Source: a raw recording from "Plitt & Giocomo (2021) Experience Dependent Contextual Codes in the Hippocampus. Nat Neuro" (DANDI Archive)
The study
Head-fixed mice run virtual linear tracks whose appearance is blended between two extremes (morph 0 and 1) during two-photon imaging of hippocampal CA1. The authors ask how prior experience shapes the coding of position and context.

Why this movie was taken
It is one of many sessions, not chosen for what it shows. Awake male mouse F3 (CaMKII-cre hemizygous) is in the frequent morph group, which saw all morphs equally often. Excitatory neurons in the pyramidal layer express GCaMP6f (AAV1-CAG-FLEX), brighter as calcium rises when a neuron fires. Left: fluorescence. Right: same field, rise above each pixel's clip median divided by local noise; fine speckle is noise. The clip lasts 44.95 s (140 frames, about 0.32 s apart); five raw frames are averaged per frame, pixels binned 2x2, frames rigidly aligned and smoothed over neighbours, so fast events are blurred and constant activity is hidden on the right. Scale not recorded. Laps: 68 (morph 1) to 1.0 s; 69 (morph 1) 2.8-24.6 s; 70 (morph 0) 26.5-40.9 s; 71 (morph 1) from 42.8 s. The mouse is nearly still at about 6-10 s (111 cm). Rewards: 18.4 s (314 cm), 37.7 s (376 cm). Licking: 5.5-20.4, 21.7-22.7, 28.3-39.1 s.

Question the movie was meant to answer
Which cells are active, when, and does their activity relate to position, track, running or reward?

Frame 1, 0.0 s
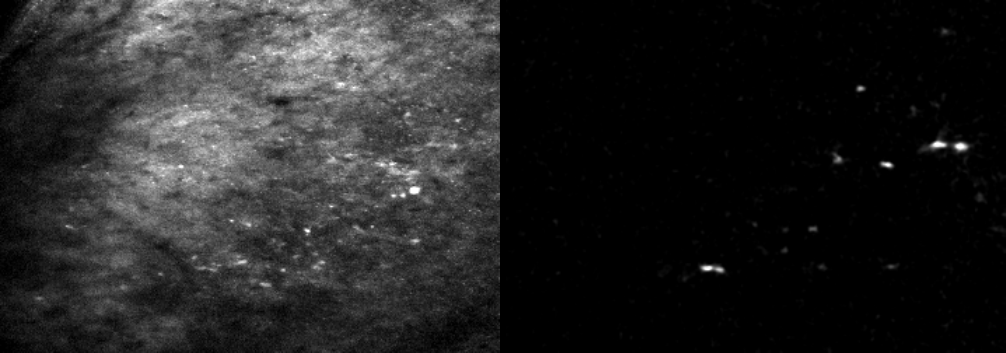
CA1 is in a sparse state as the mouse finishes lap 68 on the morph 1 track: only a few pyramidal neurons carry raised calcium, while most of the layer stays near baseline. Two neighbouring sources are strongly active, with a smaller one nearby and another compact pair farther off. Faint extensions beside one member of the first pair may be its dendrites or adjacent neuropil.

These excitatory cells receive input from CA3 and entorhinal cortex, inhibited by local interneurons that are unlabelled here. Spikes open voltage-gated calcium channels, and GCaMP6f binds the incoming calcium and brightens, then fades over several hundred milliseconds, so each signal reports firing in roughly the last second. In other work, many CA1 pyramidal cells are place cells that fire in one stretch of a track, and some remap when the context changes. The experiment asks how prior experience with the morphs shapes that code; here, morph 1 laps and one morph 0 lap allow a small comparison.

The brightest cell in the raw fluorescence shows no rise above its own median, so its brightness probably reflects heavy expression or persistently high calcium. The active cells could be coding the track's end, but running or chance firing would look the same in one frame.

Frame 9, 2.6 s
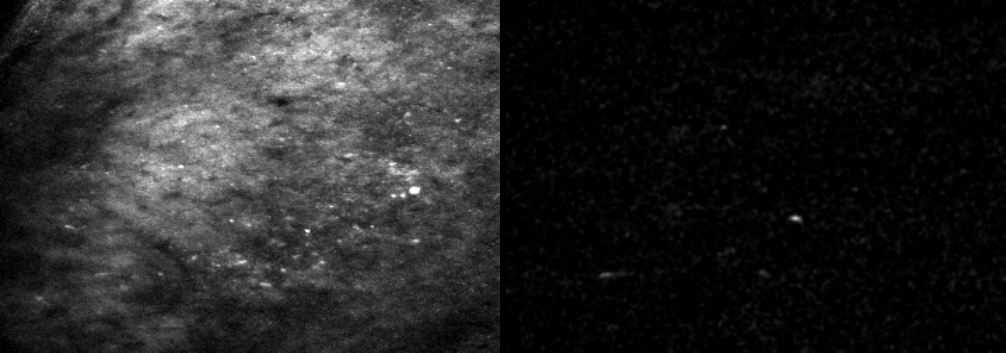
CA1 passes activity from one small group of pyramidal cells to another as lap 68 ends, then falls nearly quiet in the gap before lap 69. The strongly active pair and the distant compact pair are still bright at 0.3 s but have largely faded by 1.0 s, as expected if they stopped firing while calcium was cleared and GCaMP6f released it; the smaller source near the first pair holds to 1.0 s. A different cell beside that pair is bright by 1.0 s and stays so until 1.6 s, and another joins it at 1.3 s. Both have mostly faded by 2.3 s, when a single, separate cell becomes active and remains so at 2.6 s. A second, distant cell has also just begun to brighten at 2.6 s, shortly before lap 69 opens.

This staggered order argues against one shared rise driven by arousal or movement. It would fit cells tuned to successive positions near the track's end, or to the transition between laps, but one pass cannot show that. The test is whether the same cells return in the same order at the ends of other laps.

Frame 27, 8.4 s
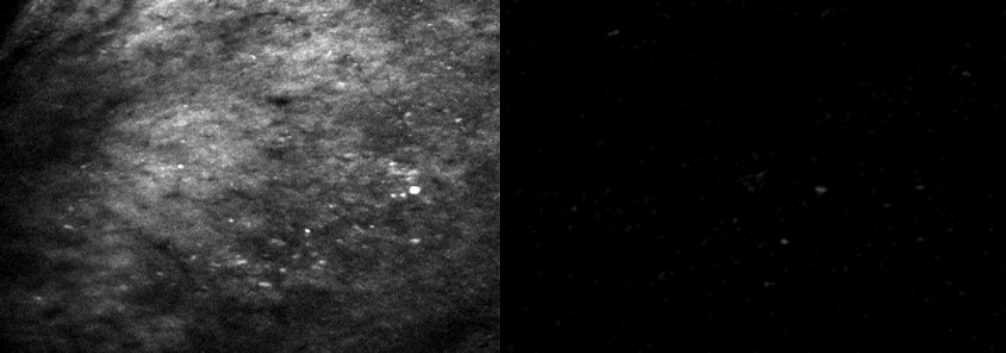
CA1 recruits a new set of pyramidal neurons as lap 69 starts, then quiets when the mouse stops near 111 cm. The cell active at 2.6 s is off by 3.6 s, while the distant one that was just rising peaks at 2.9-3.2 s as the lap opens. One central cell then fires strongly from 3.6 to 4.9 s, alongside a far-off cell that peaks at 3.9 s and fades slowly; two others are active at 4.5 and 5.5 s. This turnover fits place cells tuned to successive early positions, though running or lap onset could also drive it.

As the mouse slows and licking starts, at about 5.5 s, several faint sources come up together, including an elongated one. By 6.5 s almost nothing remains, and the elongated source, a neighbouring cell and the far-off cell recur only weakly around 7.4-7.8 s. In other head-fixed mice, place cells still code location while the animal sits in their field, but at roughly a third of their running rate (PMC13400744), which would leave such weak signals at 111 cm. The tissue texture does not change more than elsewhere, so a focus shift is an unlikely cause of the quiet.

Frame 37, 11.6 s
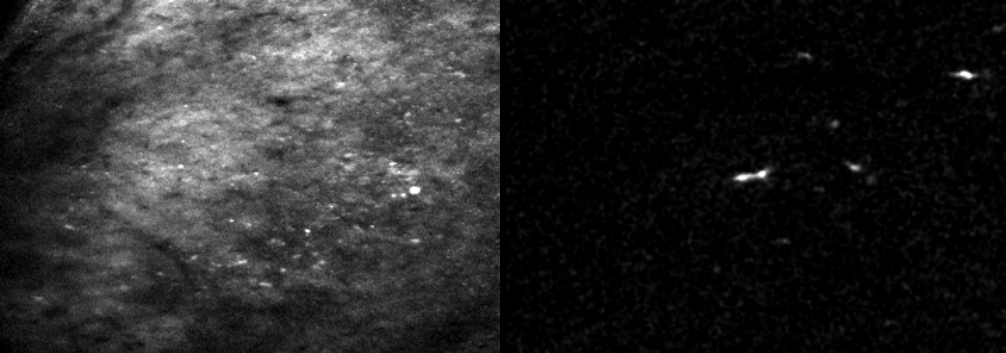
CA1 recovers from its quiet state around when the stop ends, bringing in pyramidal neurons one after another. One distant cell begins to rise by 9.4-9.7 s, while the mouse is still at 111 cm, and becomes strong only from 10.7 to 11.6 s, once the mouse is creeping forward. A second fires moderately from 10.0 to 11.0 s and has largely faded by 11.6 s, just as a paired, elongated source becomes very strong and others appear. That elongated source is the one that came up weakly as the mouse slowed and again during the stop; it is probably two adjacent cells, or a cell with a dendrite.

The earliest rise cannot be caused by a change of position, so arousal or preparation to move may start it. Renewed running, still only about 10 cm/s, probably restores theta-linked drive and strengthens cells with fields near 111-125 cm, which would explain why the elongated source fires before, during and after the stop. Their staggered order does not fit one shared running signal, but cells could also follow speed or time since the stop. Licking spans both the quiet and active phases, so it alone cannot explain the increase, and reward has not yet come.

The elongated source's selective, strong rise makes a focus shift an unlikely explanation for its present activity.

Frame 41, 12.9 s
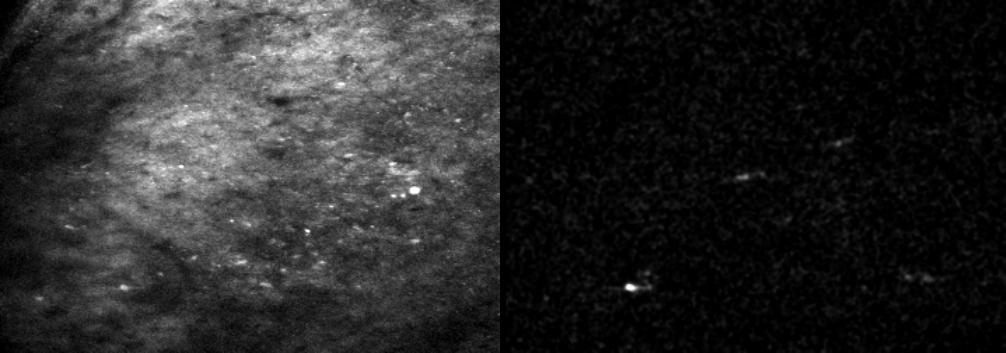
CA1 hands activity from the cells recruited after the stop to a new pyramidal neuron, with overlapping responses rather than a clean switch. The distant cell that led the restart is weak by 12.3 s and gone by 12.6 s, while another cell far from it peaks around 12.0-12.3 s and has faded by 12.9 s. A second elongated source is active mainly at 12.3-12.6 s. The new neuron begins to rise at 12.3 s and is strong by 12.6-12.9 s, when it also brightens in raw fluorescence; faint extensions beside it may be dendrites.

The first elongated source holds until 12.3 s, then decays over about 0.6 s, plausible for calcium clearance and GCaMP6f unbinding once firing stops. Its two parts fade together, which makes one cell with a dendrite more likely than I first suggested, though two co-firing neighbours remain possible.

Overlapping place fields crossed in sequence would produce this turnover. Licking continues throughout, so licking alone cannot select these cells, but elapsed time or speed still could.

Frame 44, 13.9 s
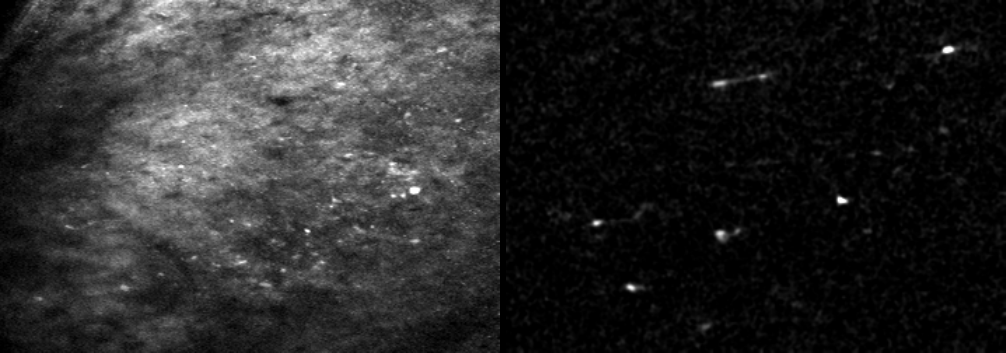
CA1 brings several scattered pyramidal neurons into activity within about 0.6 s, a fuller but still sparse ensemble. A compact cell, a cell with a short side branch and a pair of spots joined by a thin line all begin to rise at 13.3 s and are strong by 13.6 s. A distant cell starts at 13.6 s and is bright by 13.9 s, also in raw fluorescence, just as another with a thin, curved extension appears. The neuron that rose at 12.3 s persists but weakens, while the second elongated source fades away.

The paired spots brighten together along their connecting line, so they are probably parts of one neuron, with spikes spreading into a dendrite and opening calcium channels there.

Overlapping place fields would fit, as would a shared visual cue or speed change, since three onsets nearly coincide. Reward delivery cannot be the trigger, as it is still over 4 s away, but anticipation could contribute.

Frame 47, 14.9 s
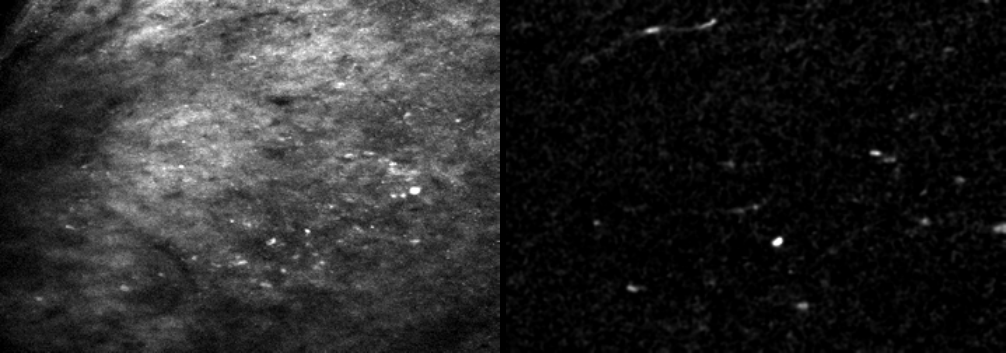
CA1 replaces most of the ensemble active at 13.9 s within about a second, and activity stays sparse as lap 69 continues. The branched cell and the paired spots lose most of their signal by 14.2 s and have essentially gone by 14.6 s; the distant cell and the one with a curved extension fade later, by 14.9 s. Meanwhile another pyramidal neuron begins at 14.2 s and is strong from 14.6 s, also brightening in raw fluorescence, and a second newcomer peaks at about 14.2-14.6 s with a fainter neighbour following.

A long, thin process near the field edge lights along much of its length from 14.6 to 14.9 s. It is probably a dendrite lying in the imaging plane, filled with calcium by back-propagating or local dendritic spikes; its soma cannot be identified.

Staggered exits and entries continue to favour successive place fields, without excluding elapsed time or speed. Reward is still over 3 s away, so its delivery drives none of this.

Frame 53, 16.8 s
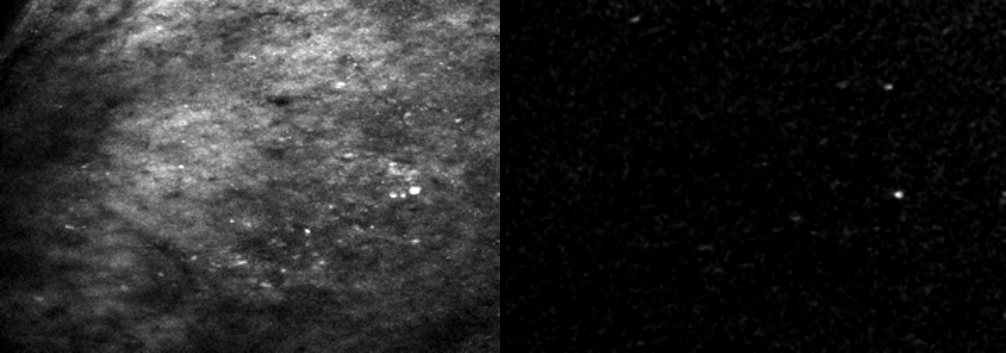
CA1 lets the ensemble active at 14.9 s lapse faster than it recruits replacements, so activity nearly disappears by 16.2 s before one new pyramidal neuron fires strongly. The dominant cell weakens from 15.5 s and is almost gone by 16.2 s, a fade consistent with calcium clearance after firing stops. A source with two linked spots peaks near 15.2 s and fades by 15.8 s. In the long process, the thin end darkens by 15.5 s while a brighter swelling lingers; thin dendrites generally clear calcium quickly, so the swelling may be thicker or closer to the soma.

One cell peaks at 15.5 s and stays modestly active throughout. Another begins at 16.2 s and is strong by 16.5-16.8 s; it is a small source beside the brightest raw cell.

This lull comes while the mouse licks and runs steadily at about 26-29 cm/s through roughly 240-270 cm, so a quiet field does not require immobility or slowing. Few imaged cells may have fields along this stretch, although a brief change in inhibition or attention could do the same.

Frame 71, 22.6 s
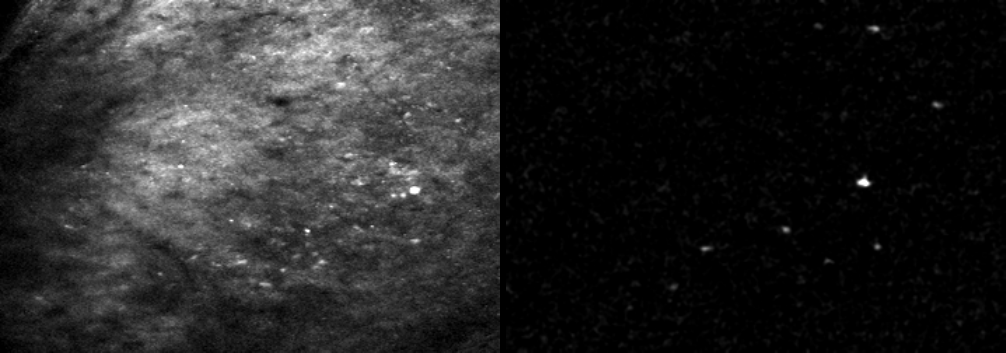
CA1 moves from a brief lull into strong, sustained firing around the reward, then switches to a different ensemble. One pyramidal neuron and a distant cell are rising by 17.8 s, and the first from 17.5 s, before reward at 18.4 s, so its delivery cannot have started them. By 18.8 s both are strong, joined by an elongated source, a neighbour of the first neuron and several others.

The distant cell has mostly faded by 19.1 s and the neighbour by 19.7 s, but the first neuron stays bright until 21.0 s. The elongated source dips at 19.4 s and then recovers to stay strong until 21.0 s, so it probably fired a second bout; another cell peaks at 20.4-20.7 s. GCaMP6f fades much faster than this, so these cells keep firing while the mouse stands almost still at 314 cm, either because it lingers in their place fields or because they respond to reward or its consumption. Strong firing at 2 cm/s also shows that stillness alone does not silence CA1. The elongated source had already fired at 11.0-12.0 s, near 120 cm and without reward, so it is not purely a reward cell.

By 21.7 s, as the mouse runs on, both sustained sources are faint. A cell beside the elongated source takes over and persists at 22.6 s, while several others that appear with it largely fade. Their exits and entries at different times rule out one uniform reward response.

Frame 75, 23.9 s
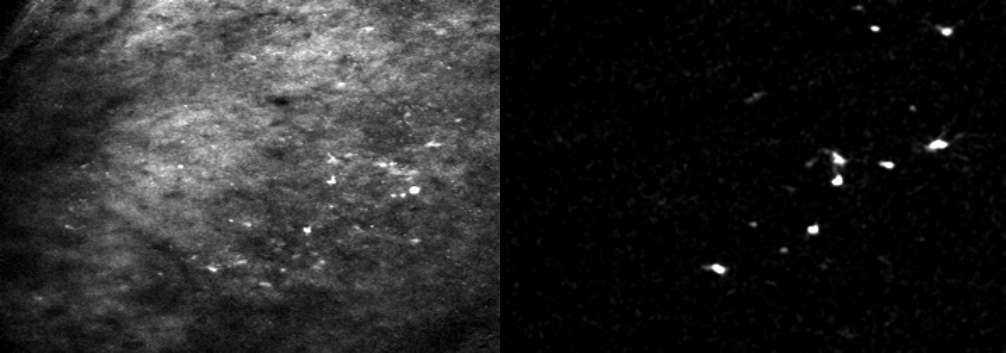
CA1 swaps the small group left from the reward period for a larger, strongly firing ensemble as lap 69 nears its end. The cell that took over by 21.7 s dims by 23.0 s and is nearly gone by 23.3 s, while a distant cell peaks around 23.0-23.3 s and then weakens. From 23.3 s about half a dozen other pyramidal neurons start to rise, and most are strong by 23.6-23.9 s, several also in raw fluorescence.

In one close pair, the second member becomes strong about 0.3 s after the first, so they are probably two cells despite a faint link. Fine processes around another bright cell are probably proximal dendrites invaded by spikes.

Licking ended at 22.7 s and reward is over 5 s past, so neither directly explains this surge. Four of these cells sit exactly where cells were active in the last second of lap 68: the bright cell with fine processes, the smaller source near it, one of the distant compact pair and one member of the new close pair. Their return at about 400-420 cm on the same morph favours fields near the track's end. The near-coincident onsets could still reflect acceleration after consumption, and other strong cells now, such as the second member of the close pair, were silent or faint at the end of lap 68.

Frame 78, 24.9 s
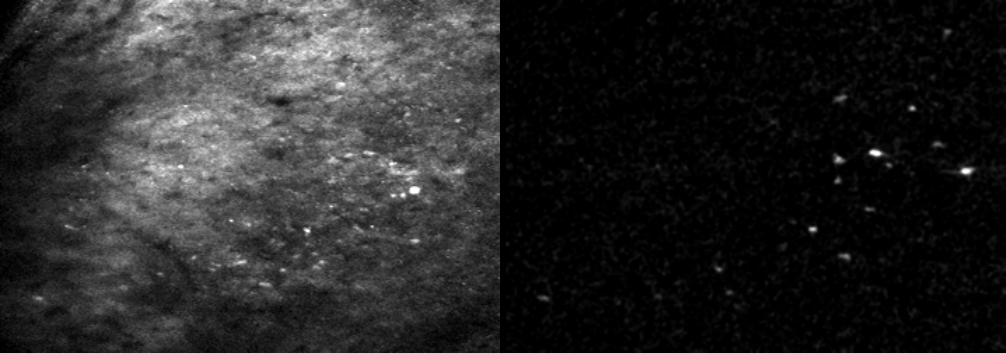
CA1 ends lap 69 by letting its late-lap ensemble go and passing activity to two other pyramidal neurons. Most of the cells strong at 23.9 s are dimmer by 24.6 s and only faint by 24.9 s, a decline that fits GCaMP6f signal decay after firing stops. Several start to fade by 24.3 s, before the lap ends at 24.6 s, so the end of the track cannot have triggered their decline.

The fine processes around one bright cell vanish by 24.3-24.6 s while its soma stays bright, as expected if thin dendrites clear calcium faster. In the close pair, the second member weakens first and the other holds to 24.6 s, which strengthens the two-cell reading.

One newcomer appears at 24.3 s and is strong by 24.6 s; another appears at 24.6 s and is strong by 24.9 s. These are the two cells that took over at the end of lap 68, in the same order: each time the first becomes strong just as the lap ends and the second follows 0.3-0.6 s later. So the handover is a repeated sequence, at least on these two morph 1 laps, which makes chance firing unlikely. Late position fits, but the mouse was running fast both times, and the second cell also fired mid-lap near 14.6 s, so it is not tuned to the lap end alone.

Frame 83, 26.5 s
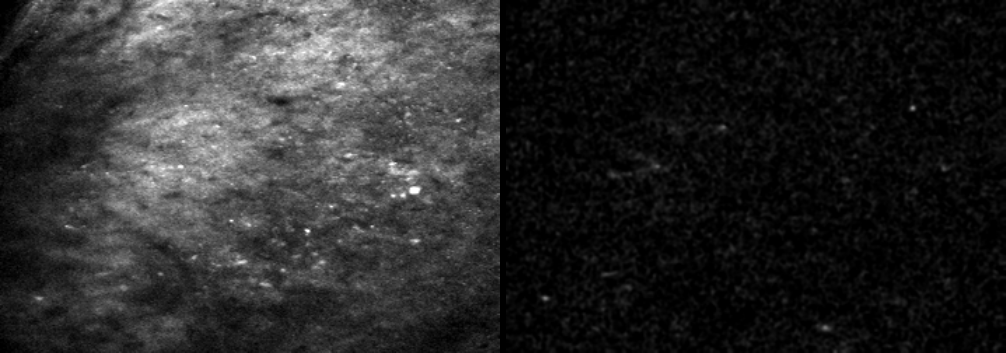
CA1 passes activity through a last few pyramidal neurons in the gap between laps, then falls nearly quiet as lap 70 opens. Of the two cells strong at 24.9 s, one fades from 25.2 s, while the other holds to 25.2 s, dims at 25.5 s and is gone by 25.9 s. A third cell, only faint at 24.9 s, is strong by 25.2-25.9 s and lost by 26.5 s. A compact neighbour brightens alongside it but fades more slowly, which probably means it fired for longer.

The compact neighbour was also active 0.6-0.9 s after lap 68 ended, where the third cell was barely detectable. The sequence shared by the two laps therefore runs on into the gap, although its strength varies from lap to lap. It could code the transition itself, a very late position, distance or continued running; neither reward delivery nor licking occurs here.

Only weak sources remain at 26.5 s, too early to show any effect of morph 0. One is the distant cell that opened lap 69, now much weaker, so the start of the lap may recruit it on both tracks. The mouse keeps running at nearly 50 cm/s through this lull, so slowing cannot explain it; few imaged cells may have fields at lap onset.

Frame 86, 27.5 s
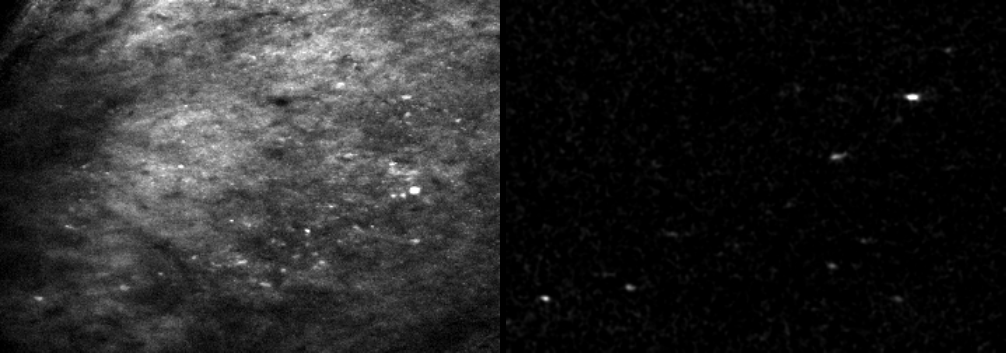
CA1 begins lap 70 by recruiting pyramidal neurons a few at a time, so the lull at the start of the lap lasts only about a second. A cell weakly active at 26.5 s peaks at 26.8 s, eases at 27.2 s and is gone by 27.5 s. A distant cell starts at 26.8 s and weakens after 27.2 s. Two others then start at 27.2 s and are clear by 27.5 s, the stronger one also brightening in raw fluorescence.

That strongest cell lies beside the compact source seen at 26.5 s, but that source had largely faded by 27.2 s as its neighbour rose. They are probably different cells, showing that adjacent pyramidal neurons can fire at different times.

Neither licking nor reward occurs here, and the mouse is already running steadily at about 47 cm/s, so none of these, nor acceleration, drives the turnover; successive early place fields fit. The strong central cell of early lap 69 stays silent, while the distant cell now active fired around 140-240 cm in lap 69. Only one far-off cell, bright at 27.5 s, was also strong early in that lap. A different map on morph 0 would do this, but one lap of each track cannot separate that from ordinary lap-to-lap variation.

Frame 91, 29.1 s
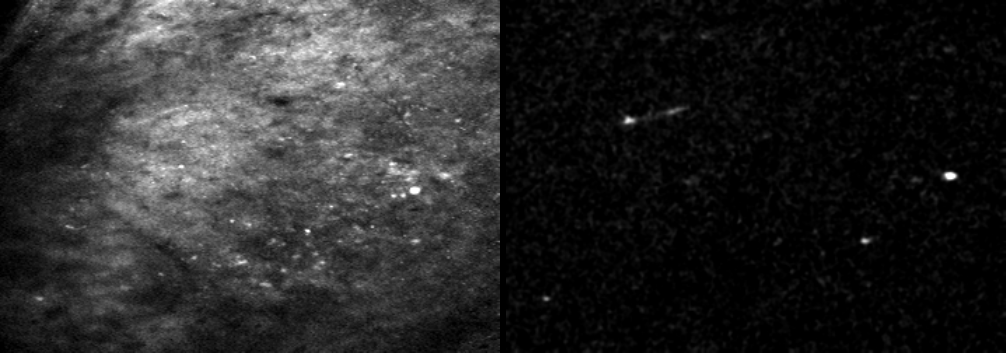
CA1 hands lap 70 from its opening group to a second set of pyramidal neurons, with clear overlap, and by 29.1 s most of both groups have faded. The strongest early cell peaks at 27.8 s and is nearly gone by 29.1 s, while a weaker elongated source is lost by 28.5 s. Three others become strong at 28.1 s. Two of these decline at different rates, one mostly gone by 29.1 s, but the third stays bright for about a second, also in raw fluorescence, so it probably keeps firing.

Two of the three are already rising at 27.8 s, before licking starts at 28.3 s, so licking cannot have recruited them; the third rises mainly at 28.1 s, too close to lick onset to order after temporal blurring. The cell that is mostly gone by 29.1 s lies exactly where one fired at about 195-240 cm in lap 69, yet here it fires near 60-100 cm. Such a shift could mean remapping between morphs, several fields, or a cell not driven by position.

A further cell appears faintly at 28.8 s and is clear by 29.1 s together with a long, straight process, probably its dendrite invaded by spikes. Sampling is too slow to tell whether calcium rose first in soma or dendrite. Its onset follows licking, so position and licking both remain possible.

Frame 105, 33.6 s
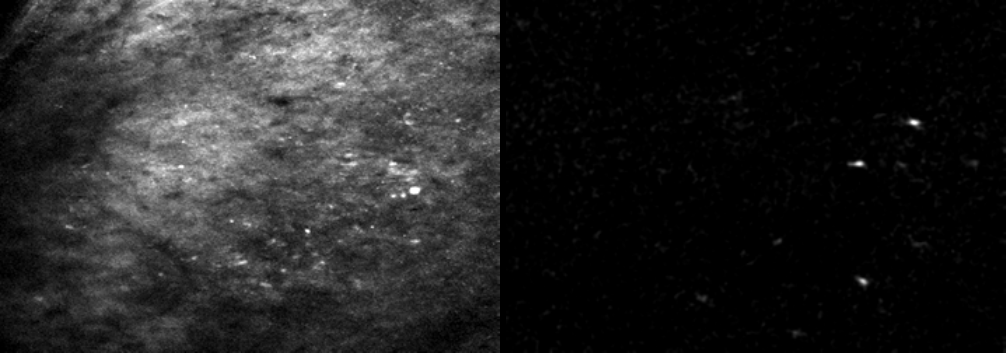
CA1 carries lap 70 forward through a relay of pyramidal neurons, and one of them fires in two separate bouts. The straight process lit at 29.1 s is gone by 29.8 s while its source stays weakly active, as expected if a thin dendrite clears calcium faster than its soma. A central cell is strong by 30.7 s, holds to 31.4 s and is weak by 32.0 s. A second peaks near 31.4 s, and a neighbour of the central cell dominates at 32.0 s but is faint by 33.0 s.

A cell with a short side process is strong at 31.4 and 32.0 s, undetectable at 33.0 s, then strong again at 33.6 s, process included. Slow decay cannot explain that return, so it probably fired anew: two place fields, or interrupted firing in one. Two other cells are also strong at 33.6 s, one already faint at 33.0 s.

Licking spans this turnover and reward is 4 s away, so neither licking alone nor reward delivery accounts for it; position remains plausible, as do speed and time.

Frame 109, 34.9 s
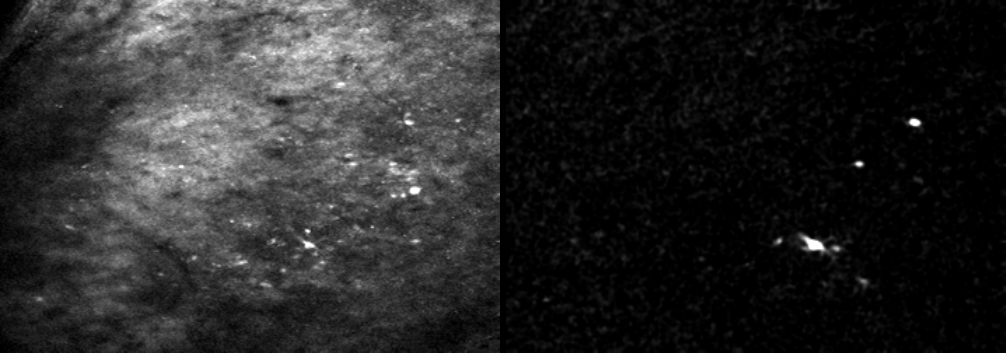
CA1 adds one very strongly firing pyramidal neuron while the three cells active at 33.6 s peak and then wane, so this part of lap 70 is carried by overlapping responses from few cells. The newcomer is barely detectable at 34.0 s but strong by 34.3 s, also in raw fluorescence, and stays bright to 34.9 s. Processes extend from both ends of it, probably dendrites filled with calcium by back-propagating spikes; so abrupt a rise suggests a burst, though spikes are not resolved. A compact source beside it strengthens by 34.9 s and could be a neighbour or a dendrite crossing the plane.

The two stronger earlier cells peak around 34.0-34.3 s, then lose their side processes by 34.9 s while their somata stay bright, again fitting faster dendritic clearance. The third weakens only at 34.9 s.

Licking continues throughout and reward is almost 3 s away, so place fields remain plausible, with reward anticipation or speed unexcluded.

